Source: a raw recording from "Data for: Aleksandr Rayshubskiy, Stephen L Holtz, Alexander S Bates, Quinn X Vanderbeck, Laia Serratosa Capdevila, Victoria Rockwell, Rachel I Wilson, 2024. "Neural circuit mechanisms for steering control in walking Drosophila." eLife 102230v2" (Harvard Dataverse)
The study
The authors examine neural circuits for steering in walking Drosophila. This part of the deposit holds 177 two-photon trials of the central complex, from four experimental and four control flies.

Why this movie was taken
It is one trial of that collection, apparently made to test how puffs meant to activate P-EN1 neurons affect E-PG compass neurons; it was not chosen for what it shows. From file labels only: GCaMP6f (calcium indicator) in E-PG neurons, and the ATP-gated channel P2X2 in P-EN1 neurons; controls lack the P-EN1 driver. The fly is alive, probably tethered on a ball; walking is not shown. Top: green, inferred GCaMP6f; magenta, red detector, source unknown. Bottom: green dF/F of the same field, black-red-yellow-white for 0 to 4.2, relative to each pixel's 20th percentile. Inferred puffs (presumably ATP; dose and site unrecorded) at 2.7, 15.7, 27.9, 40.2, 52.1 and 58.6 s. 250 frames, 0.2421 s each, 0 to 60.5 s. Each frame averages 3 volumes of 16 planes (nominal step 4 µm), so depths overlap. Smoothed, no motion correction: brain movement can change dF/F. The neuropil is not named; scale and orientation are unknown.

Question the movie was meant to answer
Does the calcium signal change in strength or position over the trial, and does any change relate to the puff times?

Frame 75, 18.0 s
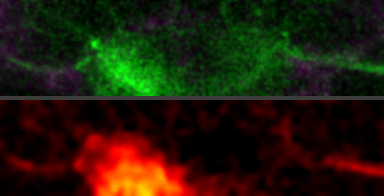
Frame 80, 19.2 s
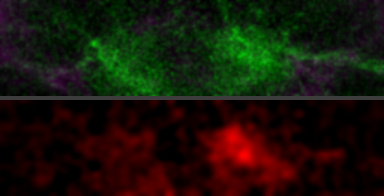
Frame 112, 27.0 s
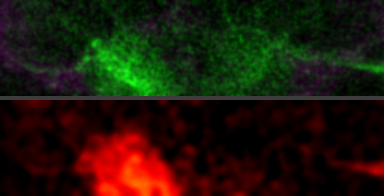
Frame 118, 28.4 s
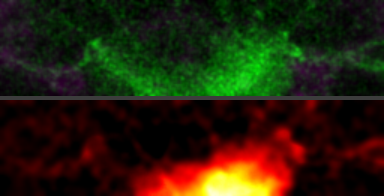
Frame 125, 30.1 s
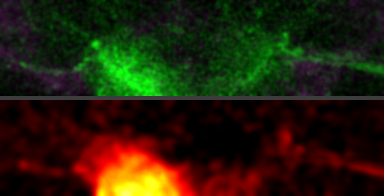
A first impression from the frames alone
Extra bump strength travels with the bump after it leaves the puffed sectors. Frames: the bump that returns to the flank is stronger at 18.0 than at 14.8 s, and stronger at 30.1 than at 27.0 to 27.5 s. At 43.0 s the bump in the upper second lobe is far stronger than unprompted bumps there at 19.2 or 37.9 s. The return at about 5 s looks closer to its pre-puff strength, so the effect is not shown for every puff. If ATP only drove fixed P-EN1 cells, excess calcium should stay at the landing sectors. Inference: the E-PG to P-EN1 loop may carry a transient rise in gain around the ring, the fly may walk faster after puffs, or ATP may spread to more P-EN1 cells. GCaMP6f decay cannot create high calcium in sectors that had been dark.

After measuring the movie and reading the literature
Fly compass signal sometimes returns brighter after puffs
In one recording of one fly, the brain's compass signal came back brighter than any unprompted visit to the same spot after 3 of 5 puffs (2 of 4 leaving out one blurred by brain movement), but the link to the puffs is not significant without that one, and it did not repeat in 15 puffs in a second fly.

E-PG neurons carry one bump of activity round the ellipsoid body as the fly's compass. The source puffs ATP on P2X2-expressing P-EN1 cells, sees the bump jump and studies the turn that brings it back. The reader claimed that extra strength travels with the bump. The deciding test, amplitude matched for position and walking, cannot be run here because walking is not in the files.

What is seen: a left-flank box that is dark during landing (0.03-0.16) exceeds its unprompted maximum of 1.51 after 3 of 5 testable puffs (2.44, 2.15, 1.87), or 2 of 4 once puff 1, with brain movement, is set aside. Raw and shift-corrected green agree. Light in sectors that had been dark cannot be old indicator signal, since landing signal is below 10% of peak within about 2 s. The reader's striking 43 s example reaches 2.25 against 1.34 unprompted, 1 of 5 puffs, but that box is lit to 1.20-1.45 at every landing, so it is the least clean.

What counts against it: puff-locking on the left flank is p=0.019 with all puffs but p=0.18 without puff 1. Puff 5 shows no excess. In fly 22, 0 of 15 puffs exceed the unprompted maximum off the landing site, and in its trial 11 the flank is as bright 7.5 s after one puff (1.33) as 2.4 s after another (1.31). A control without the P-EN1 driver reaches 2.15 on one flank whose other peaks are at most 1.10. So large amplitude swings need no P-EN1 drive.

Explanation, inferred: the compensatory turn comes 1.0-1.5 s after the jump, and E-PG amplitude is known to rise with angular velocity. Against this, bump speed does not predict amplitude here, the bump is bright while nearly still at 43 s and about 5 s, and a post-puff term survives the regression; bump speed is only a proxy for walking. Chance, residual P-EN1 drive and a gain change carried round the ring all remain possible. Depth movement and the cut-off lower ring could change apparent amplitude, most of all at puff 1.

The nearest paper opened, Turner-Evans 2017, already ties bump amplitude to turning. What is left is a modest excess at some puffs in one movie of one fly. The passages of the source that I read do not report it, and the earlier P-EN1 stimulation papers could not be opened. Walking data, with all trials matched for position, would decide it.

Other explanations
1. Chance: few puffs, sites picked by eye, amplitude variable everywhere. About 22%. For: p=0.18 without puff 1; 0 of 15 puffs in fly 22. Against: the three highest left-flank post-puff values top all unprompted ones; p=0.019 with all puffs.
2. Residual P-EN1 drive or lingering ATP. About 17%. For: excess fades by about 4.5 s; the 43 s site overlaps the landing zone. Against: the left-flank box was dark at landing. The source says dye showed the ATP bolus confined to the protocerebral bridge, which does not exclude spread within it.
3. Loop gain carried round the ring by the E-PG/P-EN1 loop. About 8%. For: excess in newly lit sectors in puffs 2 and 3; bright while nearly still at 43 s. Against: no excess in puff 5, no replication, not significant without puff 1.
4. Artefact of movement, depth averaging or field cut-off. About 5% for puffs 2-4, substantial for puff 1: a red-channel patch right of the ring drops 13% at 4.8 s (0.871), against 3% or less at 18.2, 30.0 and 43.1 s.
Excluded: slow GCaMP6f decay as the source of light in sectors that had been dark.

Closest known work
Nearest: PMC5440168, Turner-Evans 2017 (opened at selected passages): E-PG and P-EN bump amplitude grows with rotational velocity, and blocking P-EN output lowers the E-PG bump. Same variable and circuit; differs in natural turns and silencing, not a puff then a return. Left as new: only that some post-puff returns in one movie exceed unprompted amplitude at the same place.
PMC12279373, source (opened): jump and return known; return amplitude not reported in passages read.
PMC9286743 (opened at passages): ring model of stimulated bump jumps; bump larger during stimulation, then stays put. No travelling excess in passages read.
PMC10881397 (opened at passages): P2X2/ATP in PFL2 raises rotational speed; different cells.
PMC10881393: opened for a word search, no match.
Green 2017 and 2019 P-EN1 stimulation: the two ids tried from memory were not available, so an amplitude result there is not excluded.

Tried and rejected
Regression of amplitude on bump speed: no relation; post-puff term +0.69 dF/F, not taken as proof since frames are autocorrelated and bump speed is not walking. Indicator decay: rejected for the left flank. Saturation and repeated frames: rejected. Shift correction of the green panel by the red channel: left-flank maxima stay 2.23, 2.14, 1.88 against 1.54, so sideways shift does not make the effect; depth change is not corrected. Projection and averaging: a mean over 3 volumes blurs in time and would not create a higher peak; a depth-averaged view can move ring tissue in or out, likeliest for puff 1; the lower ring is cut off, so the bump's true peak may be out of frame and a position change can look like an amplitude change. The 60 s excerpt limits the unprompted sample. Raw green, brought to linear, agrees with dF/F. Upper right as a clean off-landing test: rejected. Pooling fly 22 as support: rejected. First control analysis failed as no off-landing sectors could be defined; redone on the whole ring.

